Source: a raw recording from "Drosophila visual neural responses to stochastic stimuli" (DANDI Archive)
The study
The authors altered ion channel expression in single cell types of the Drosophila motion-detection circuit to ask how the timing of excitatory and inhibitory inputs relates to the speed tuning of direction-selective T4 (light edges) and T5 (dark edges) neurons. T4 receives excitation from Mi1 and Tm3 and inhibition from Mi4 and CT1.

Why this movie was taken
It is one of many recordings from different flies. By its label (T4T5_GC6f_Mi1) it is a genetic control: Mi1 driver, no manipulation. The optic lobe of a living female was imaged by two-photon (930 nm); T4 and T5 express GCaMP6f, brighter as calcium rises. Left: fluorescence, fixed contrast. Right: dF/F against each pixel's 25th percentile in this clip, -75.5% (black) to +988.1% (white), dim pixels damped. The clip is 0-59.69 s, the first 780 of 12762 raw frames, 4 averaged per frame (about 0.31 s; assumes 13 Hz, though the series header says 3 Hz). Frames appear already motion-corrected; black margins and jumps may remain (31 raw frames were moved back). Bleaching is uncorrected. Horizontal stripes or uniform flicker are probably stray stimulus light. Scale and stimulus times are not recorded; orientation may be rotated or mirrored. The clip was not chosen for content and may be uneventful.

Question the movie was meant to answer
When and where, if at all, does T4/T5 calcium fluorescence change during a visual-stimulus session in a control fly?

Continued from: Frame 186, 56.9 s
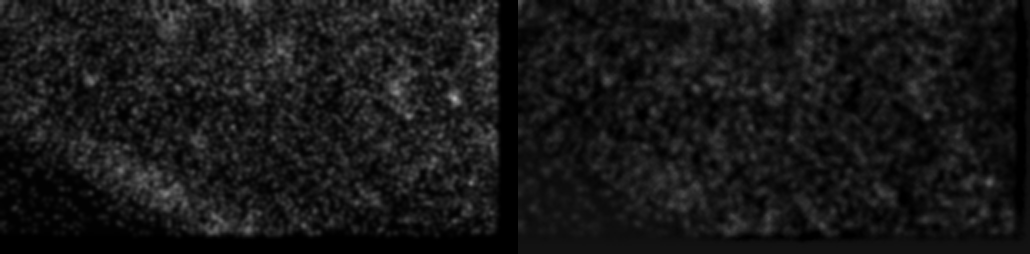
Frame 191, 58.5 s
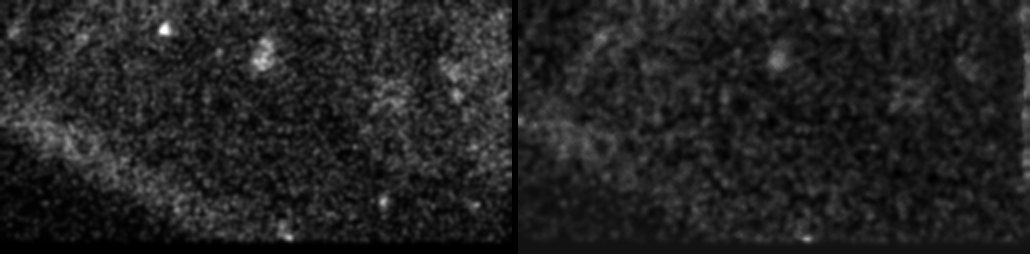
T4/T5 calcium rises further along the border band, and the active zone moves from mid-band toward the outer end. Puncta brighten mid-band at 57.2 s, the rise covers most of the band by 57.5 s, and by 58.5 s dF/F is strongest at the outer end, at about 170%, while mid-band falls below 100%. The first episode opened the same way, at 8.6-10.2 s, and another Mi1 control fly shows this outward shift both times. A bright edge recruiting columns in this order is therefore likely, and stray light is rising with it. If the band is the innermost medulla layer, dendrites of all four T4 subtypes lie in it (PMC5582866), so it need not favour one order of activation.

The upper-margin punctum returns abruptly at 57.5 s and then holds position, so depth probably shifts first and calcium better explains the later movement. A curved patch near the far edge flares only around 57.2 s; a curved layer in the other control lights up at that time too, so it may be terminals responding briefly. A compact cluster brightens from 57.5 s with modest dF/F. It arrives with the punctum and may be an arbor entering focus, but a patch in that place also joined the response at 9.5 s.

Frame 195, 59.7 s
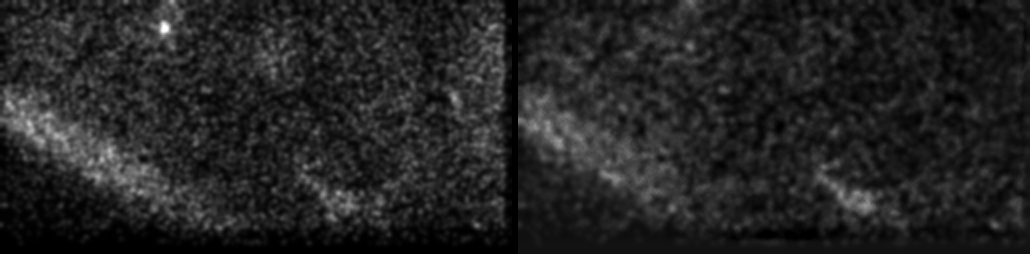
T4/T5 calcium keeps rising along the border band, so the movie ends during a third response to what is probably a brightening field. The outer end strengthens at 58.8-59.1 s and the bright, grainy zone extends inward from there. At 59.7 s dF/F is still highest at the outer end, about 310%, against 200% mid-band and 100% at the lower end. The peak has therefore not yet moved inward; the band looks as it did at 11.1-11.7 s, before mid-band took over.

The early rise, the outward shift and this outer-end climb repeat the first episode about 48 s later, and another Mi1 control fly repeats them on the same schedule. The second episode, in between, had no such two-step start, so bright edges of at least two kinds or directions probably alternate.

An oblique group of neurites near the lower edge brightens at 59.7 s with clear dF/F. A similar patch appeared there at 11.7 s, and the other control lights up at this place and moment, so it is probably the deeper partner and not only new structure, although the tissue does shift at 59.4 s. The compact cluster fades while the upper-margin punctum persists, which argues against a large depth change. The clip ends before any decay.

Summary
T4 and T5 compare excitation and inhibition from neighbouring points in visual space, so an edge moving in the preferred direction depolarises them. Calcium then enters and GCaMP6f brightens. In this control fly the population was mostly near rest, with brief episodes of shared calcium entry that followed the light. Stray screen light, seen even over unlabelled tissue, rose from about 8.6, 32.3 and 57 s and fell around 24 and 47 s. The border band responded strongly to each rise. At 8.6-13.5 s activity began at its middle and lower end, moved to the outer end by 11.7 s and returned to mid-band by 12.6 s. At 32.3-35 s the outer end led and almost the whole band peaked together at 33.8 s. From 56.6 s the first pattern began again and was still high at 59.7 s. The band barely responded as light fell, when groups in the deeper neuropil did. The brain also moved through focus. A strongly labelled arbor was prominent from 39.1 to 42.5 s in steady light, changing shape too quickly for calcium alone to explain.

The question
T4/T5 fluorescence clearly changes, most convincingly along the border band at about 9-14, 32-35 and 57-60 s, and more weakly in deeper neuropil during these episodes and at about 24-25 and 45-47 s. After subtracting the stray light, the band's two complete rises are about ten times larger than anything it does as light falls. Another Mi1 control fly with a similar layout responds at the same times and in the same places, so a visual cause is likely, although no stimulus record is stored. The even dF/F of about 60% at 15-21 and 36-45 s is stray light and not calcium. Depth changes still contribute, and the arbor at 40.9 s is not good evidence of a response. The band is probably T4 dendrites in the innermost medulla layer and the deeper neuropil probably lobula plate, but I cannot assign a layer or a preferred direction.

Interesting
First, the band responds to brightening and hardly to darkening, while deeper groups respond to both. This fits T4 dendrites in the band and mixed T4 and T5 terminals deeper in. Confidence is moderate to high for the split and moderate for the anatomy. Separate T4 and T5 drivers would test it.

Second, deeper activity sweeps toward the upper margin at 11.7-12.9 and 24.0-24.9 s and toward the lower edge at 33.5-35.1 and 45.2-47.1 s, as it does in another control. A bright and then a dark edge moving one way, followed by a pair moving the other way, would explain this; confidence is moderate. The band's order does not reverse as simply, so a single map inversion between neuropils is not enough. Stimulus records and receptive-field mapping would settle it.

Third, the band's two-step start at 8.6 s returns about 48 s later, whereas the episode between lacks it, which suggests alternating stimuli. Confidence is moderate, since the third episode is cut short. More cycles from the full recording, with a calcium-insensitive red marker to track depth, would test it.

